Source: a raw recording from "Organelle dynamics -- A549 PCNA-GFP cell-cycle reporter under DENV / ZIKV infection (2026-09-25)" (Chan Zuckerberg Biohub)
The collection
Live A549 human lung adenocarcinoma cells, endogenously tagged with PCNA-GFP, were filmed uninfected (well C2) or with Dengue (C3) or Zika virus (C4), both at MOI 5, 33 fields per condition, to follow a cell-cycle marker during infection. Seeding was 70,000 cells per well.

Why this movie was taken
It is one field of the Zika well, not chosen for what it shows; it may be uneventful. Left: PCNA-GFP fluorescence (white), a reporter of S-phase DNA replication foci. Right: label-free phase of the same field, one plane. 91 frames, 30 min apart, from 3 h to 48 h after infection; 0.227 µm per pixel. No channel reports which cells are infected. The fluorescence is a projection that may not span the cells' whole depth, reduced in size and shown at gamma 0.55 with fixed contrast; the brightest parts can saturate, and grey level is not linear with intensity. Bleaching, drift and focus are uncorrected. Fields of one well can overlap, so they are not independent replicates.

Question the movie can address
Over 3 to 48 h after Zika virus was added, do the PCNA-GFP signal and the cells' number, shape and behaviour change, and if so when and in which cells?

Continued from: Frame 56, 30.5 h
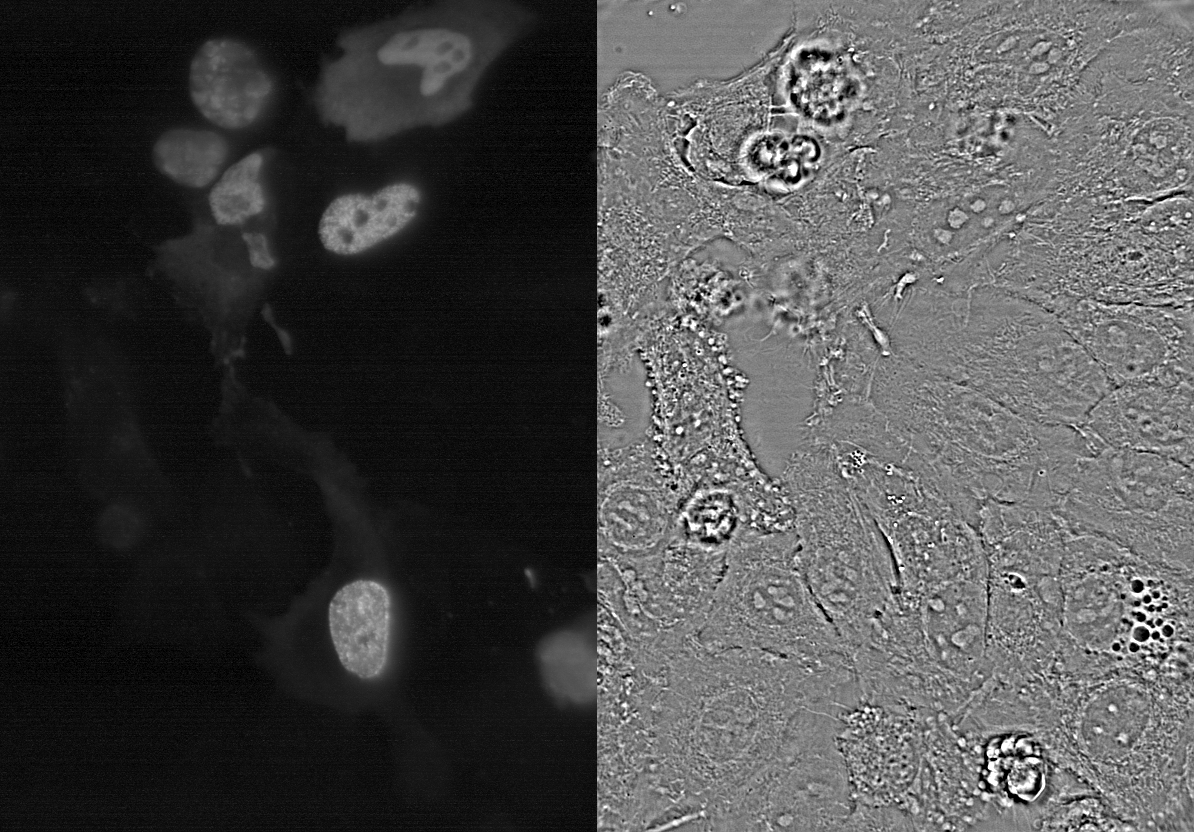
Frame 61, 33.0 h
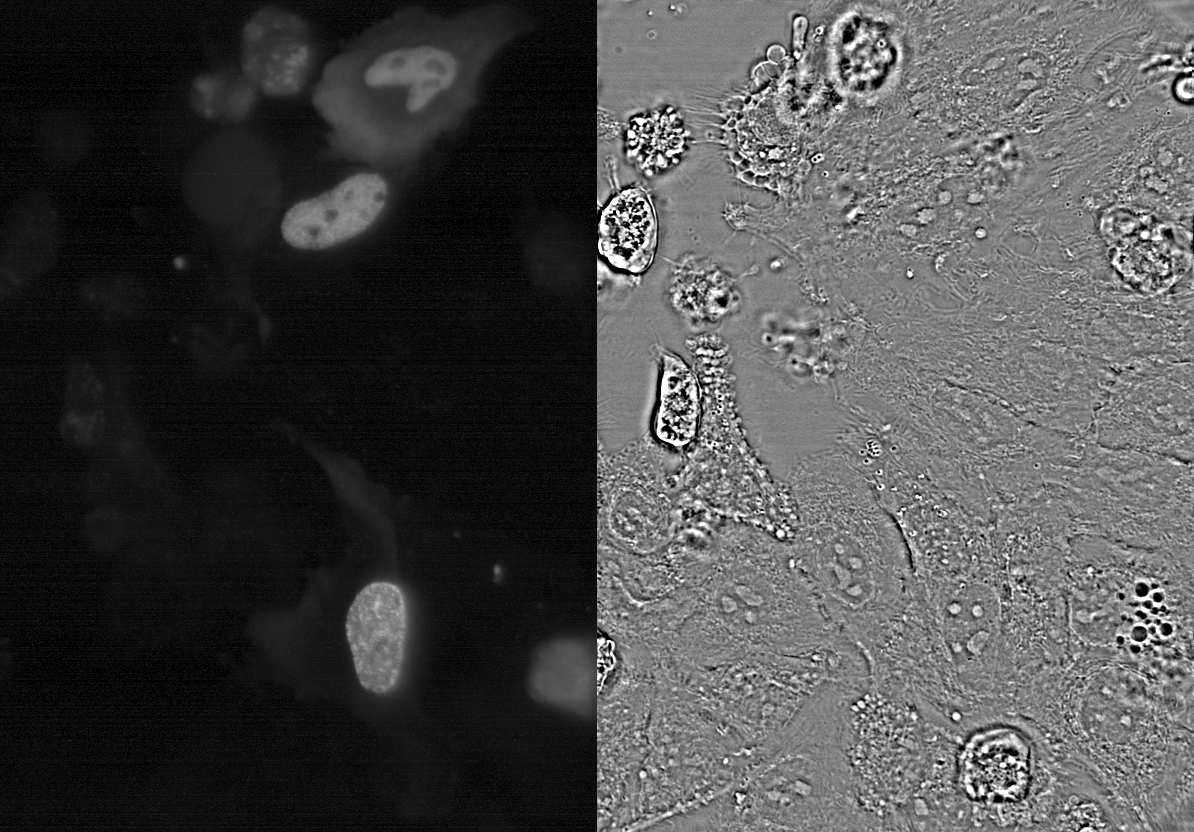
The surviving middle-cell daughter dies, so both progeny of that division are lost. At 31 h it still holds a compact, crumpled nucleus and its side body; by 31.5 h both collapse to small condensed spots while PCNA spreads through the cell. From 32 h a smooth, PCNA-filled balloon swells as its signal fades, probably through dilution or leakage. This suggests membrane failure and lysis without the packed blebbing of its sister. Zika can cause caspase-independent, vacuole-filled death in other cells (PMC7508361), but here PCNA fills one balloon rather than outlining many vacuoles, and this cell's earlier nuclear defect is an equally plausible cause.

Death also spreads among unlabelled cells: several near the open border and one on the sheet's opposite side become blebbed between 31.5 and 32.5 h, and the border cell beneath the older corpses retracts, widening the gap. Yet another cell rounds on retraction fibres at 31 h and flattens by 31.5 h, probably dividing.

Replication falters in both daughters of the lowest cell. The lower daughter lacks separate large late-replication foci 14 h into S phase, when the middle cell already had them, so it may be slower. Its sister's foci are fading: by 33 h their contrast is less than half that at 27 h while its nucleoli stay sharp, so clamps are probably leaving the DNA without having passed through a mid- or late-S pattern.

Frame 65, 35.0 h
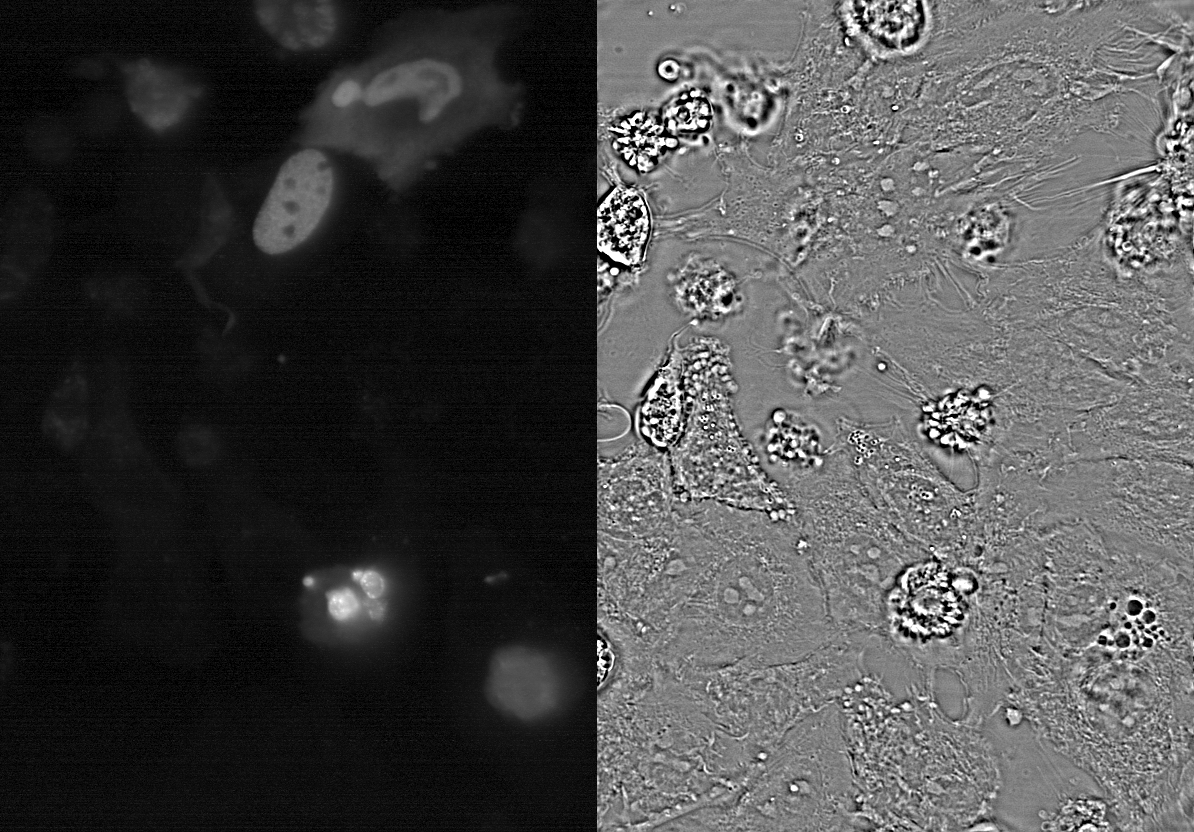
The lower daughter dies by probable apoptosis before any clear late-replication pattern appears, about 15 h after S-phase entry. At 33.5 h it is still spread, with a full-sized nucleus whose mottling has just softened; by 34 h its cytoplasm has retracted into dense blebs while the nucleus shrinks and indents. PCNA is compacted and bright at 34.5 h, and by 35 h it sits in separate rounded bodies, consistent with caspase-driven actomyosin contraction followed by nuclear fragmentation. The slow S phase might reflect stress before death, but the cell was spreading normally until about 30 min before collapse.

Its sister stays spread, yet its PCNA is almost smooth by 34–35 h, close to its pre-S state, only 8 h after S entry and without a bright rim or large late foci. Since other S phases here last about 15 h, replication has probably shut down early rather than finished, though an unusually short S phase cannot be excluded. Shared lineage does not synchronise death exactly. The cell with cytoplasmic PCNA has a more strongly curved nucleus and, at 35 h, a new bright body alongside it: a nuclear fragment or an overlying corpse.

Unlabelled cells also collapse at the open border and opposite side, reopening gaps in the sheet. Spreading death suits progressive Zika injury, but neighbour loss or culture stress remains possible.

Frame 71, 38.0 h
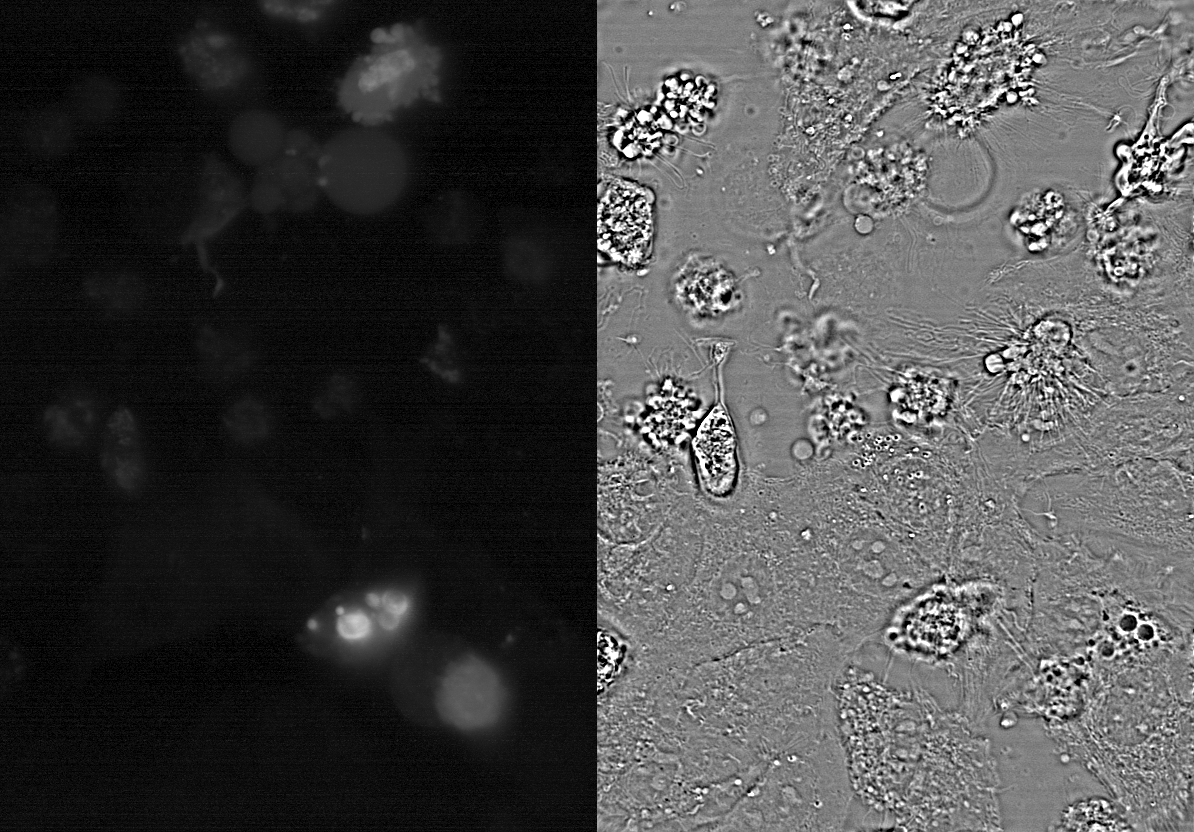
Death now reaches the remaining prominent PCNA-labelled spread cells. The lower daughter's sister is spread at 35 h, its oval nucleus and nucleoli intact and its PCNA nearly smooth. By 35.5 h the cell is a blebbed ball and PCNA sits in separate rounded fragments, which compact further by 36 h, fitting apoptosis. At 36.5 h PCNA floods a swelling cell, then fades in large blisters from 37 h, probably as membranes fail (secondary necrosis). The lower daughter's corpse instead keeps bright PCNA fragments 4 h after collapse, so the timing of lysis varies.

The cell with cytoplasmic PCNA remains spread until 37.5 h, while the bright body inside its outline flattens against the curved nucleus, which favours a nuclear fragment over a corpse. It then contracts and blebs by 38 h, its nucleus crumpled, so it survived long with a deformed nucleus before abrupt collapse.

A granular border cell blebs at 36 h but re-elongates into a shrunken spindle by 37 h, so contraction was not immediately terminal. Another cell collapses on retraction fibres at 38 h, while lower cells stay flat. The accelerating loss fits Zika injury, but infection remains unmarked.

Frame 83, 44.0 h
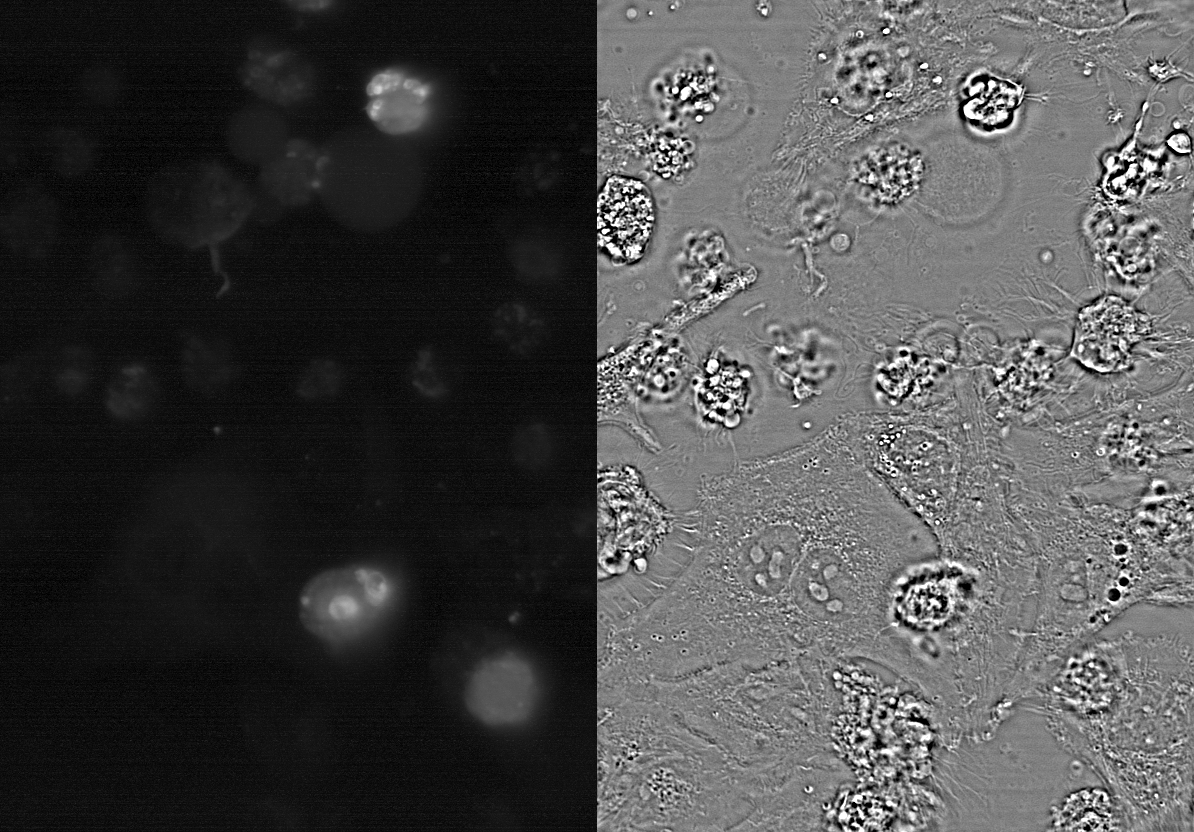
Death now reaches the lower sheet, while the labelled corpses degrade by different routes. A flat, granular patch of the lower sheet contracts abruptly into a blebbed mass between 43.5 and 44 h; whether this is one dying cell, two adjoining cells or a reversible contraction is not yet clear. Cells on both sides of the sheet collapse onto retraction fibres at 43.5–44 h. The border spindle rounds and blebs by 40.5–41 h without recovering, so its earlier re-elongation was only a reprieve.

The lower daughter's PCNA spreads from bright fragments into the cell body at 38–39 h, leaving ring-like remnants. Nuclear barriers probably failed while the outer membrane still retained protein, since the signal then persists. The cell with cytoplasmic PCNA compacts by 39 h and stays bright and clumped without ballooning, whereas older balloons fade, consistent with continuing leakage.

Some unlabelled cells remain spread with intact nucleoli, and one extends into cleared substrate. No division is evident. Uneven survival could reflect staggered infection, differing susceptibility or culture stress. With no prominent PCNA nucleus left alive, PCNA now reports corpse integrity rather than cell-cycle stage.

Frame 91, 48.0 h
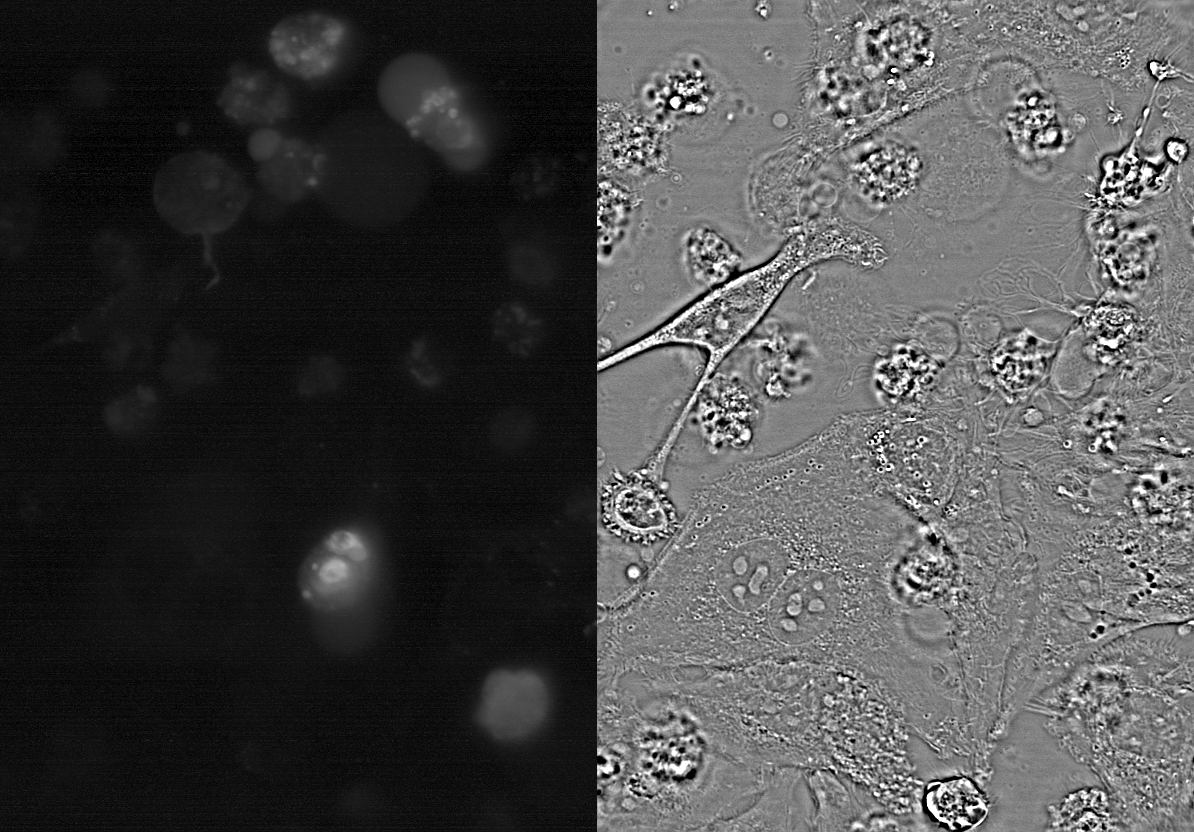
Membrane failure is now overtaking labelled corpses that had stayed compact. The cell that had cytoplasmic PCNA stays clumped until about 46.5 h, begins to smooth by 47.5 h and balloons by 48 h into PCNA-filled blisters around its fragments. This is about 10 h after its collapse and fits secondary necrosis. The lower daughter also grows a dim PCNA-containing blister at 48 h. At the sheet's side, an unlabelled body rounds tightly by 46 h and becomes a pale balloon by 47.5 h, a similar route.

In the lower sheet, a flat granular cell lies where the patch contracted, beside a blebbed ball that never respreads, so probably one cell died while its neighbour recovered. Division may not have ceased: a cell at the lower margin draws in at 45.5 h, is round on retraction fibres at 46–46.5 h and is flat by 47.5 h, probably mitosis though its daughters are partly out of view. One survivor crawls into the cleared substrate, elongating past corpses while a thin process stays attached to a blebbed neighbour. The large lower binucleate cell remains flat with intact nucleoli.

About two dozen shrunken or ballooned bodies now lie in the field. Three uninfected fields of the same experiment hold at most one or two each at 48 h, among spread and still dividing cells, so this loss is not ordinary culture wear; which of these cells were infected remains unmarked.

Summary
In these A549 cells, PCNA clamps load at replication sites during S phase and return to the nucleoplasm afterwards, so their pattern reports cell-cycle stage. Early on, the sheet proliferated. The lowest cell passed from late S (10.5 h) through a short G2 to division (13–13.5 h). The middle cell entered S phase at 4 h, replicated for about 15 h and divided by 22 h. The lowest cell's daughters entered S phase at about 18.5–19 h and 26.5 h, but neither reached a clear late-S pattern.

A first probable death, in an unlabelled cell, appeared at 18 h. The binucleate cell collapsed at 24 h and deaths clustered from 25 h. Both middle-cell daughters died (27 and 31.5–32 h), then both daughters of the lowest cell (34 and 35.5 h), and the cell with cytoplasmic PCNA collapsed at 38 h. Most showed blebbing and nuclear breakdown typical of apoptosis, and several corpses later ballooned, probably as membranes failed. By 48 h about two dozen corpses lay among bare substrate and a few spread survivors, one of them migrating.

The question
PCNA, cell number, shape and behaviour all change, so the descriptive question is partly answered. Until about 23 h, labelled cells completed S phase and divided (4, 10.5, 13, 19–22 h), with no uniform arrest; the 15 h S phase matches uninfected cells (15.5 h in one, at least 15 h in another). Unlabelled cells kept dividing beside dying ones (25.5, 29, 31 h) and perhaps once at 46 h. From 24 h, blebbing and detachment spread, while PCNA fragmented, dispersed or leaked (24.5, 27, 34–38, 48 h). Death struck cells with smooth PCNA and cells in S phase, so it was not confined to one stage.

Three uninfected fields went on dividing and held at most one or two shrunken bodies each at 48 h, whereas a second Zika field held about a dozen. Heavy late death therefore goes with the Zika well. Blebbing, perinuclear droplets and lobed nuclei are not specific, because uninfected cells show them too. One well per condition, possibly overlapping fields and no infection label mean the cause in any given cell, and the death rate, remain uncertain. Only a handful of cells could be staged.

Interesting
1. The sister of the lower daughter lost its replication foci within about 8 h of S entry, without a late-S pattern, an hour or two before it died. The two daughters entered S phase about 8 h apart yet died only 1.5 h apart. Replication may shut down ahead of death, on a clock set by something other than cell-cycle stage. The fading is measured in one cell and its cause is a guess. Pulse-label DNA synthesis and stain for viral antigen and γH2AX, comparing sister pairs in mock and Zika fields.

2. The labelled binucleate cell showed no S phase for 21 h before dying. A549 cells have wild-type p53, and failed cytokinesis can stabilise p53 and arrest cells (PMC5287111), though arrest is not universal (PMC554097), so it may have been an arrested tetraploid. An unlabelled binucleate cell stayed flat at 48 h, but its cycle stage is unknown. The lack of S phase is sure; arrest is only likely. Stain p21, measure DNA content and deplete p53.

3. The cell with cytoplasmic PCNA kept a curved nucleus for about 15 h before collapsing. Zika replication membranes gather on one side of the nucleus in A549 cells (PMC13288479) and might deform it, but lobed nuclei occur in uninfected fields, and this cell's nuclear-to-cytoplasmic PCNA ratio (about 2.5) resembles that of a newly divided daughter (2.6), so impaired import is not needed. The deformation is clear, the viral link weak. Image NS3 or double-stranded RNA with a nuclear-import reporter and a lamin marker.

